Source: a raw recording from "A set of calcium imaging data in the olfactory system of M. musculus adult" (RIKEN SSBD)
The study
Two-photon GCaMP calcium imaging in living adult mice, from sensory neurons in the nose to mitral/tufted cells in the olfactory bulb. It compares activity during nasal airflow and during odors at several dilutions.

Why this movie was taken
It is one trial of a series pairing guaiacol or acetophenone with periodic or continuous airflow. This one is guaiacol 1:1000 with periodic airflow, one artificial sniff per 0.6 s; odor, dilution and airflow are inferred from file labels (the airflow also from the series' signals). The cells are mitral/tufted, probably dendrites in glomeruli (inferred); GCaMP variant not recorded. Both panels show the same 509 x 24 µm strip, 0.66 µm per pixel. Top: fluorescence (gray). Bottom: change from the 47-52 s mean; black none, red +30%, yellow +80%, white +150% or more, blue -25%, cyan -50%. It is blurred by 4 µm, detector offset not subtracted. The 207 frames, each the mean of 3 scans, are 0.106 s apart, from 47.0 to 68.8 s of a 76 s recording. Stimulus times are not recorded; odor onset near 54 s is inferred from other signals in the series. Motion and bleaching are uncorrected; no sniff trace is supplied.

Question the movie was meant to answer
Does fluorescence along the strip change with the artificial sniffs or with the odor, and if so where and when?

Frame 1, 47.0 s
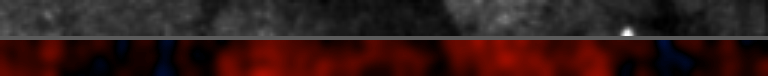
Mitral and tufted cells carry the olfactory bulb's output. Each typically sends one apical dendrite into a single glomerulus, where it branches into a tuft and receives glutamate from the axons of nasal sensory neurons that share one odorant receptor. Local interneurons restrain both partners. Calcium enters the tuft through synaptic receptors and voltage-gated channels, so GCaMP brightness reports excitation, smoothed by the sensor's slow decay. In other work, many sensory neurons also respond to air pressure, so even clean airflow can drive the bulb rhythmically. Here a pulse arrives every 0.6 s, and guaiacol should later add receptor-specific drive; the question is which glomeruli follow the sniffs, the odor or both.

Odor has probably not arrived yet. The dendrites show uneven resting fluorescence, with denser neuropil beside dim gaps, probably tufts next to glomerular borders or vessels. Two broad stretches, each a little over 100 µm long and so plausibly one or two glomeruli, sit modestly above their own 47-52 s mean, while much of the tissue toward both ends is near or slightly below it. This may be the calcium peak of one airflow pulse, but spontaneous activity, early bleaching or slight motion could look the same in a single frame. The small, very bright spot shows no matching rise, so its brightness alone is not evidence of activity.

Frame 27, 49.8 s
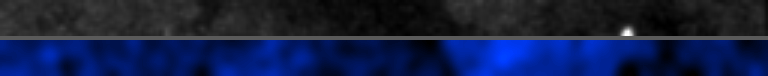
The mitral/tufted dendrites are cycling between higher and lower calcium along nearly the whole strip, before the inferred odor onset. Fluorescence falls from 47.0 to 47.4 s, is low at 48.0 s, is back above the mean at 48.4 and 48.8 s, passes near it at 49.3 s and is low again now. The three low moments fall at about the same phase of a 0.6 s cycle, as expected if each air pulse drives the sensory neurons, though these few samples cannot prove the period.

The stretch beyond the sharp dim border swings most, about 25% below its mean at the troughs, so its glomerulus probably gets the strongest airflow drive. A trough need not mean inhibition: the reference averages peaks and troughs, so low values may simply be calcium clearing between pulses. Recovery argues against the bleaching raised earlier, and the fixed border against sideways motion; movement in depth remains possible. The 47.0 s pattern now looks less confined to two stretches.

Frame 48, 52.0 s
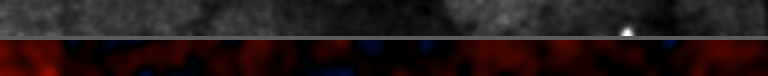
The mitral/tufted dendrites are still following a rhythm that fits the airflow pulses, and no sustained rise yet suggests an odor response. Calcium climbs from the 49.8 s trough to above the mean in most tissue by 50.2 s, is mixed at 50.5 and 50.8 s, peaks across most of the strip at 51.2 s, falls well below the mean at 51.7 s, and has crested again and begun to fall by 52.0 s. The cycle lasts 0.60 s, the interval between air pulses, and in companion trials with continuous airflow this rhythm is absent before odor, so it does depend on the pulses.

Neighbouring stretches are slightly out of step. At 50.5 s the middle is just above its mean while its neighbours are still below it; at 50.8 s this reverses. Averaged over cycles, the middle leads the tissue beyond the dim border by about 0.02 s and the far end lags it by about 0.04 s. At 51.2 s the first stretch has a weak crest rather than a late one. These stretches are probably separate glomeruli with small differences in response latency to airflow, as reported in other work. The tissue beyond the border still swings most, about one and a half times as much as the first stretch or the part of the middle next to the narrow dim gap.

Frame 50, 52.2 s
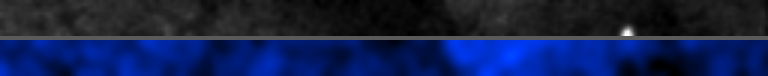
The mitral/tufted dendrites are between airflow peaks, with calcium apparently clearing along almost the whole strip. From modestly above the mean, fluorescence drops below it nearly everywhere within 0.1 s and is lower still at 52.2 s, four 0.6 s cycles after the 49.8 s trough.

The fall is slightly staggered. The end stretch that was highest at 52.0 s is still near its mean at 52.1 s, as is a patch near the opposite end, while the stretch just beyond the dim border is already low and becomes the lowest, about 20-25% down. This fits glomeruli with slightly different airflow phases. The dim middle's smaller percentage change may partly reflect unsubtracted detector offset.

An exponential decay with a time constant near 0.25 s, plausible for calcium clearance plus a fast GCaMP, would produce a fall of this size in half a cycle. Movement in depth is therefore not needed to explain it, though a small contribution cannot be excluded. Nothing yet suggests odor.

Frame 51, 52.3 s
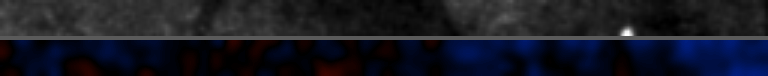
The mitral/tufted dendrites are leaving the trough, probably because the next air pulse has begun to drive sensory input and calcium is entering the tufts again. Within 0.1 s, most tissue up to the dim border returns to about its 47-52 s mean. The stretch just beyond the border rises from about 20-25% below to only about 5% below, the largest recovery, while the end past the small bright spot stays low.

The dim middle is thus at its mean before its neighbours on the far side, much as at 50.5 s, three 0.6 s cycles earlier. That repeat supports a consistent order among glomeruli, with the far end lagging. The scattered patches above the mean are too weak and fragmented to count as separate responses.

GCaMP can rise this fast, but a dim gap in the neuropil also becomes clearer, so some movement in depth remains possible. This is recovery within the airflow rhythm, not evidence of odor.

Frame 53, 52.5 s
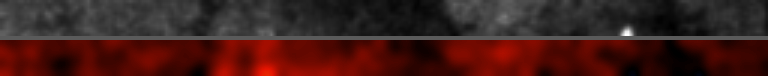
The mitral/tufted dendrites have gone from trough to peak of one airflow cycle in about 0.3 s, probably as synchronous sensory input depolarises the tufts and opens calcium entry routes. Most of the strip jumps from near or below its 47-52 s mean to roughly 8-14% above it by 52.4 s, two 0.6 s cycles after the 51.2 s peak.

The far end past the small bright spot is only back to its mean at 52.4 s and modestly above it at 52.5 s, so it still lags, by less than one frame on average. Meanwhile the first stretch is already levelling off or slipping slightly, and the part of the middle next to the narrow dim gap climbs to nearly 20%, the strongest rise, as expected if glomeruli peak at slightly different phases. The stretch beyond the dim border has caught up with the dim middle, so the middle's lead is brief.

The staggering favours neural timing, although movement in depth may add to the shared jump. This looks like another airflow peak, before the inferred odor onset.

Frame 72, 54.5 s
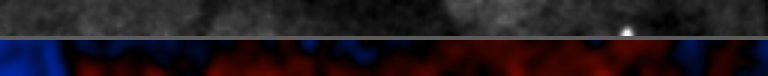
The mitral/tufted dendrites keep cycling with the airflow, but glomeruli fall out of step around the inferred odor onset. Calcium is low nearly everywhere at 52.8 s, slightly raised at 53.1 s and low again at 53.9 s; the stretch beyond the dim border falls furthest, about 20-25%. Its crests also weaken, to only about 5% near 53.7 and 54.3 s against 14-21% before, while the first stretch keeps its full crest, reaching about 20% at 54.3 s.

At 54.5 s, one cycle after the 53.9 s trough, the tissue beyond the border is instead slightly raised, at a moment when airflow alone should leave it lowest, and the outermost 40 µm of the near end is about 10% low. This is probably the first of the guaiacol drive: in the companion trial with continuous airflow, the same tissue is the first to rise strongly at this moment. One mismatched cycle could still include timing jitter. The outermost 40 µm now has a sharp edge, so the first stretch is probably not one unit, as I had treated it.

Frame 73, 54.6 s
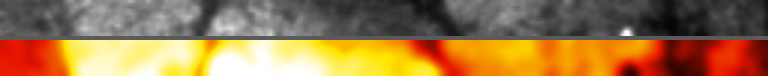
Guaiacol has probably now reached the receptors, because the mitral/tufted dendrites take up far more calcium than at any earlier airflow peak. Within 0.1 s the first stretch inside the outermost 40 µm jumps from near its mean to more than doubled. The part of the middle next to the narrow dim gap reaches about +140%, fading to roughly +80-90% toward the dim border. Beyond the border the rise is about 60%, and past the small bright spot only about 10-30%.

Odor-laden air probably recruits many receptor types at once, with synchronous glutamate release depolarising the tufts. The jump falls close to the expected airflow trough, with the next airflow crest not due until about 54.9 s, so odor rather than the air pulse sets its timing. A companion guaiacol trial with continuous airflow shows a jump at least as large at the same moment, so no air pulse is needed.

Smaller rises at the dim gap, border and bright spot argue against a uniform gain change, and the stable borders against sideways motion. The outermost 40 µm climbs from about −10% to about +35%, supporting a separate unit. The 54.5 s mismatch was probably this response starting. Whether it persists remains open.

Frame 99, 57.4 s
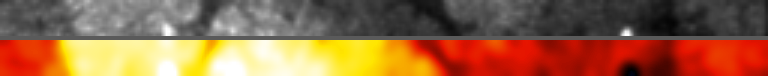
Guaiacol first excites nearly all the glomeruli and then splits them. At 54.7-54.9 s the mitral/tufted dendrites of the outermost 40 µm, first stretch and adjacent middle all reach about +140-150% or more, and both the tissue beyond the border and the far end about +75-80%. The outermost 40 µm then collapses to roughly +50% within 0.3 s, whereas the tissue beyond the border declines slowly, at first with hardly any trough between pulses.

The first stretch and adjacent middle keep a raised calcium level with large swings. Both exceed about +150% at 56.0 s, fall to about +50% and +70% at 56.9 s, then rebound. They never reach baseline in these frames, so continuing odor drive probably outlasts calcium clearance between pulses. Folded on the 0.6 s cycle, 55.0, 55.6 and 57.4 s share a phase. Across them the first stretch holds slightly above +100%, whereas the stretch beyond the border drops from roughly +75% to +30% and the outermost 40 µm from about +90% to +35%. Receptor adaptation or lateral inhibition could cause this. Both ends come near baseline at 56.4 and 56.9 s.

A new bright point in the first stretch, absent at 54.6 s, persists from 55.0 s. It appears at the same place after odor onset in companion trials, so it is probably an activated cell or process.

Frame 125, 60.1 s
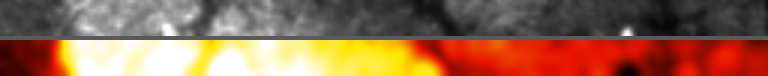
Guaiacol's effect has settled into a repeating state: mitral/tufted dendrites of the first stretch and adjacent middle hold raised calcium and swing hugely every 0.6 s. This probably reflects pulsed odor delivery more than the air pulses, because a companion guaiacol trial with continuous airflow shows nearly the same rhythm here while odor is on. Folded on the 0.6 s cycle, 57.4 and 59.2 s share a phase, as do 58.3 and 60.1 s; the first stretch nearly repeats itself, just over +100% and then about +140%. Beyond the border the crests have levelled off near +35%, so the adaptation or inhibition that weakened them is largely complete.

At the 58.7 s trough both strong stretches stay about 40-55% up, somewhat less than at 56.9 s, while other tissue is near baseline.

Both ends lag. They are weak at 58.3 and 60.1 s, when the first stretch is near its peak, and strongest around 57.8 or 59.7 s, consistent with later-phase glomeruli. The new bright point dips partly at troughs such as 57.6 s before staying near the display limit, so it probably takes up calcium with each pulse but clears it slowly.

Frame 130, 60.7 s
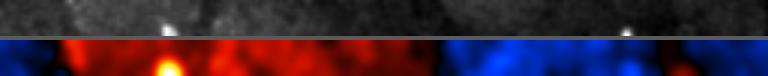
The mitral/tufted dendrites pass from peak to deep trough of one stimulus cycle, probably as sensory input pauses and calcium clears. The first stretch and adjacent middle crest at 60.2 s, near or above +150% in many places, then fall over about 0.4 s to roughly +20-25%.

Timing differs among glomeruli: tissue beyond the border is already declining at 60.2 s, while the far end climbs to about +50% and the outermost 40 µm peaks only near 60.3 s. This directly supports the end lag inferred earlier.

Beyond the border, calcium falls to about 15-20% below its mean, close to the pre-odor troughs, so little odor-driven elevation outlasts the pulse there. The strong stretches stay raised, but lower than in earlier odor-period troughs. This may be a better-sampled minimum or waning odor drive; since the next rise is due about now, the coming frames can help decide. The newer bright point stays far brighter than its surroundings, fitting a structure whose calcium clears more slowly than the surrounding tufts.

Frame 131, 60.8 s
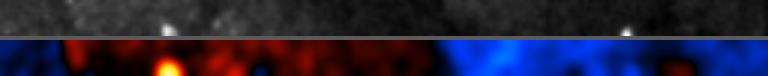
The mitral/tufted dendrites keep losing calcium when the rhythm predicts a peak, so the odor pulse due now has probably not come. Counting 0.6 s cycles from the crests at 52.4 and 60.2 s puts the next one at about 60.8 s. Instead, the first stretch and adjacent middle slip from roughly +20-25% to about +5-10%, with a small patch in the middle touching its mean. In a companion guaiacol trial with continuous airflow, calcium also falls after the 60.2 s crest, so losing the odor pulses is enough to cause this.

The tissue beyond the border sinks slightly further, to about 20-25% below its mean, and both ends are low too. The outermost 40 µm has stopped falling, though, which hints at a weak response to airflow. In companion acetophenone trials with the same airflow, the far end crests near 60.9 s, so the air pulse itself was probably delivered and most tufts failed to respond to it. Adaptation or inhibition left by the odor would explain that. The newer bright point persists, clearing more slowly than its surroundings.

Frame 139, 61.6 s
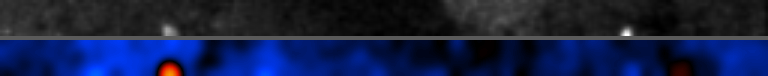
Guaiacol drive has probably ended or fallen sharply. The mitral/tufted dendrites of the first stretch and adjacent middle lose the raised calcium held since 54.6 s, with a time constant of about 0.25 s, and are below their 47-52 s mean by 61.0 s. Tissue beyond the border bottoms out about 30-40% down at 61.2 s, below its earlier troughs. A longer pause in effective input contributes, but so probably does inhibition or adaptation after odor: with continuous airflow, where no pulse can be missed, the same tissue also falls over 20% below its pre-odor level.

Airflow then drives a response about two cycles after the 60.2 s crest, but it excites glomeruli unequally. Beyond the border, calcium jumps to about 10-15% above its mean at 61.4-61.5 s and is back near it at 61.6 s, and the outermost 40 µm rises by about as much from its trough, while the formerly strongest stretches stay 10-20% low with hardly any rise. Receptor adaptation or lingering inhibition may leave them less responsive. The rise stopping at the border argues against shared movement in depth.

The newer bright point fades several times more slowly than the tufts around it, as expected of a slowly clearing active structure.

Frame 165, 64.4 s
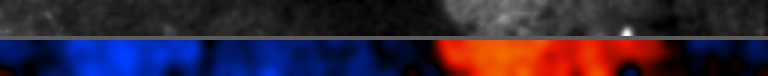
Airflow now drives the glomeruli in the reverse of their odor-period ranking. The mitral/tufted dendrites beyond the border reach about 40-60% above their mean at 62.0, 62.6 and 64.4 s, all whole 0.6 s cycles after the 60.2 s crest, and dip about 10% below the mean at 63.0 s. These peaks are two to three times the pre-odor ones, and the rhythm keeps its old phase.

The first stretch, which guaiacol drove hard, instead stays about 20% low even at those phases, swinging only about 5% against 24% before odor; the middle is also low. Its sensory neurons may be desensitised: in other work, peripheral adaptation explains weaker bulb responses after long odor exposure (PMC4585128). Lasting inhibition could contribute. Weakened lateral inhibition from the first stretch is a poor sole explanation for the neighbours' larger responses: after acetophenone, airflow responses beyond the border grow just as much, although that odor drove the same tissue strongly and left the first stretch above its baseline.

The newer bright point fades into its surroundings by 64.4 s with a time constant near 1.3 s, and fades similarly in the other guaiacol trial with periodic airflow, consistent with slow calcium clearance. Overall gain change cannot explain such opposite shifts.

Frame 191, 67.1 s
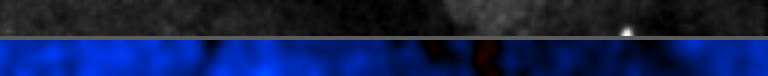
The glomeruli keep their post-odor ranking, but those guaiacol excited most are slowly regaining their airflow response. Beyond the border, the mitral/tufted dendrites still respond strongly: calcium peaks about 45-60% above its mean at 64.4, 65.7 and 66.2 s without obvious decline. It is about 10% low at 64.8 s and near its mean at both 65.3 and 67.1 s, three 0.6 s cycles apart, so the airflow rhythm keeps its phase.

The first stretch remains about 10-25% low, but not flat: it is least depressed when its neighbours peak, and the middle comes close to its mean at 65.7 s. Sensory input is therefore probably weakened rather than lost. The first stretch's swing has grown from about 5% near 62-63 s to 12-13%, still about half its pre-odor size, and its average level has risen too. Such recovery over seconds fits receptor desensitisation or inhibition wearing off, and is not what bleaching would produce.

At 66.7 s the far end is rising in step with the tissue beyond the border, from a lower level, so its lag during odor has not lasted.

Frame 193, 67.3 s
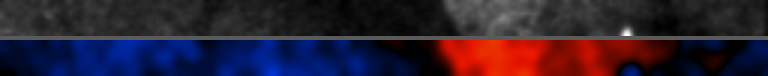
The mitral/tufted dendrites beyond the border go from the low point of one airflow cycle into the next upstroke, probably as a new pulse triggers synchronous sensory input. Calcium there slips to about 10% below its mean at 67.2 s, then reaches roughly 30% above it within 0.1 s. This rise comes one cycle after the raised state at 66.7 s, so airflow drive remains strong and well timed.

The rise has two levels: it is strongest in the first 65 µm or so past the border, then steps down to roughly 20% toward the small bright spot. I had treated this as one stretch, but it may hold two glomeruli.

The far end climbs only to about its mean, and the first stretch and middle from roughly 15-20% to 10% low, so the guaiacol-driven tufts still take up calcium weakly. The rise stopping at the border again argues against shared movement, and the bright spot does not join it.

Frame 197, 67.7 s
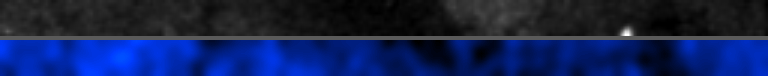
The mitral/tufted dendrites complete one post-odor airflow cycle, with calcium entering during the pulse and apparently clearing once sensory input pauses. Beyond the border, fluorescence crests at about 50-55% above its mean at 67.4 s, twelve 0.6 s cycles after the 60.2 s crest. It falls to about +35% by 67.5 s, to about +5-10% at 67.6 s and ends roughly 5-10% low. Airflow drive there remains strong, and the rhythm still keeps its phase.

The tissue toward the small bright spot crests at the same moment with about three quarters of the swing, so the two levels differ in strength rather than timing. The far end also peaks weakly at 67.4 s and falls in step with them.

The guaiacol-driven stretches reach only about 5-10% below their mean before sinking again, the first to about 20% low, so their coupling remains weaker than before odor. The shared fall matches the roughly 0.25 s decay seen when the odor ended, so calcium clearance and GCaMP decay can account for it without movement in depth.

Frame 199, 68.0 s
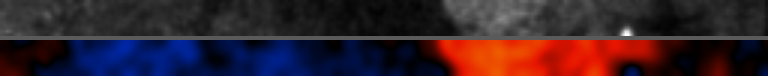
The mitral/tufted dendrites enter another post-odor airflow cycle, probably as a fresh pulse makes sensory neurons release glutamate together. Beyond the border, calcium first creeps from about 5-10% below its mean to near it at 67.8 s, then jumps to roughly 40% above it within the next 0.1 s, one 0.6 s cycle after the previous upstroke. The airflow drive therefore still keeps its phase and strength.

The first 65 µm past the border climbs highest, while tissue toward the small bright spot rises with it to about +30%. This repeated difference in strength supports, without proving, two glomeruli there.

The guaiacol-driven first stretch only rises from about 20-25% to 10-15% low, but the outermost 40 µm passes slightly above its mean. That contrast again suggests a separate unit. Its odor response began just as strongly but soon became much weaker, which may have left its input less desensitised or inhibited, a guess.

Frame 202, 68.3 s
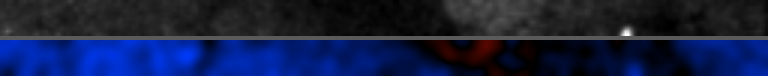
The mitral/tufted dendrites complete another airflow response: calcium tops out, then apparently clears as sensory input pauses. Beyond the border it crests at about 40-55% above its mean at 68.1 s, roughly one cycle after the previous crest, falls to about +15-30% at 68.2 s and is near its mean by 68.3 s. Similar peaks in consecutive cycles suggest that airflow drive there remains strong. The first 65 µm stays higher than the tissue toward the bright spot at the crest and during the fall, again compatible with two glomeruli.

Both ends drop slightly below their means by 68.2 s because they start from a lower crest; scaled to its own swing, the far end falls together with the tissue beyond the border. The outermost 40 µm goes from slightly above its mean to about 15% low. The neighbouring first stretch reaches only about 5% below its mean before sinking to about 20% low, a swing of roughly 15%. That is three times what it managed just after odor, though still short of its pre-odor 24%. Guaiacol's aftereffect, probably desensitisation or inhibition, is therefore wearing off but still present.

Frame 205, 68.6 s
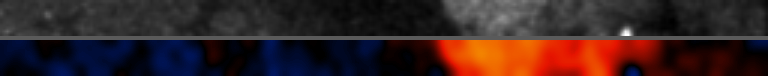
The mitral/tufted dendrites finish clearing one pulse's calcium and take up the next, so airflow drive persists to nearly the end of the movie. Beyond the border, calcium sinks to about 10-15% below its mean at 68.4 s, reaches roughly +10-15% at 68.5 s and +40-50% now, one 0.6 s cycle after the previous upstroke. The first 65 µm again rises highest, with about +30-40% toward the small bright spot.

The far end is still low at 68.5 s and slightly above its mean now. Relative to its own swing, it rises and falls in step with the tissue beyond the border, so a weaker response from a lower level describes it better than a lag.

The guaiacol-driven first stretch recovers from about 20% to 5% low, and the middle nearly reaches its mean: still weakened, but now clearly coupled to airflow again. The outermost 40 µm stays near or slightly below its mean, so its contrast with the first stretch at 68.0 s is not clearly repeated. The rise stopping at the border still favours glomerulus-specific drive over shared movement.

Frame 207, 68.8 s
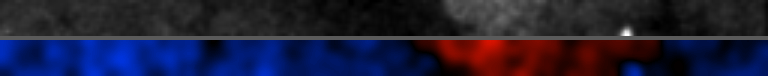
The mitral/tufted dendrites reach one more airflow crest and then lose calcium, probably as the pulse of sensory input ends. Beyond the border, calcium holds near 30-50% above its mean at 68.7 s, then drops to roughly +10-20% within 0.1 s, with the first 65 µm still highest. The guaiacol-driven first stretch is already slipping at 68.7 s and ends about 15% low. Calcium clearance and GCaMP decay can account for the fall.

Fluorescence along the strip therefore changes with both stimuli. Nearly all the tissue follows the 0.6 s rhythm before and after odor, and companion trials with continuous airflow lack it at those times, so it depends on the artificial sniffs. Guaiacol probably adds its strongest lasting drive to the first stretch and adjacent middle from 54.6 s to about 61 s, with a rhythm that continuous airflow does not abolish. Afterwards these are depressed and nearly uncoupled from airflow, then partly recover over about 7 s, while the tissue beyond the border responds more than before the odor. Desensitisation and altered inhibition could both contribute, and this movie cannot separate them.

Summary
Mitral and tufted cells receive glutamate from nasal sensory neurons in glomeruli, and local interneurons restrain both. Calcium entering their dendrites brightens GCaMP. From 47.0 s, before the inferred odor onset, calcium rose and fell along nearly the whole strip every 0.60 s, the air-pulse interval. Stretches that are probably separate glomeruli were staggered by only about 0.06 s.

Guaiacol probably arrived at 54.5-54.6 s, near an airflow trough. The outermost 40 µm, first stretch and adjacent middle rose to about +150%, and the outermost part then fell back within 0.3 s. The first stretch and middle swung with each cycle but stayed raised between pulses until about 60.7 s. Tissue beyond the dim border responded less, and its crests shrank from about +80% to +35%. After the 60.2 s crest calcium fell everywhere, to 30-40% below its mean beyond the border at 61.2 s.

When the airflow rhythm returned, the ranking reversed. From 62.0 to 68.8 s, tissue beyond the border peaked at about +45-60%, two to three times its pre-odor crests. The first stretch stayed about 20% low and barely swung at first, then regained about two thirds of its pre-odor swing.

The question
Yes, fluorescence changes with both, although sniff and odor times are inferred. The sniff response involves nearly the whole strip: 52.2-52.5 s shows a trough-to-peak rise before odor, and 67.2-68.8 s shows repeated cycles, strongest beyond the border. Companion trials with continuous airflow lack this rhythm before and after odor. The odor-related change is clearest in the first stretch and adjacent middle, from 54.6 s to about 61 s; 56.0 and 60.2 s show crests, while 56.9 and 58.7 s show calcium still raised at troughs. The rhythm during odor persists under continuous airflow, so it probably follows pulsed odor more than air pulses. The 67.3 s frame shows the later reversal, and a second guaiacol trial repeats it. Shared falls match a decay of about 0.25 s, so movement in depth is not needed, and opposite changes on either side of the border cannot be uniform movement or gain change.

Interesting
1. After guaiacol, its strongest responders followed airflow weakly while neighbours exceeded their pre-odor peaks. Sensory desensitisation is one candidate for the weak stretch. Released lateral inhibition from it is unlikely to explain the neighbours alone: after acetophenone they grew as much, although the first stretch was not depressed. I am confident of the reversal, unsure of the causes. Test: image sensory terminals and mitral/tufted dendrites together, vary dilution, and block inhibition locally.

2. No clear crest followed near 60.8 s, and calcium beyond the border fell below its pre-odor troughs. An air pulse was probably still delivered, because the far end crests near 60.9 s in acetophenone trials with the same airflow. The same tissue also dips with continuous airflow, so inhibition or adaptation after odor probably contributes. Moderately sure. Test: omit single odor or air pulses while recording nasal pressure.

3. A bright point in the first stretch appeared by 55.0 s, dipped partly at early troughs, and faded by 64.4 s with a time constant near 1.3 s, against 0.25 s around it. It brightens at the same place in companion trials, so it is probably an active cell or process that clears calcium slowly, rather than drift. Moderate confidence. Test: volumetric imaging with a structural label, including odor-free controls.

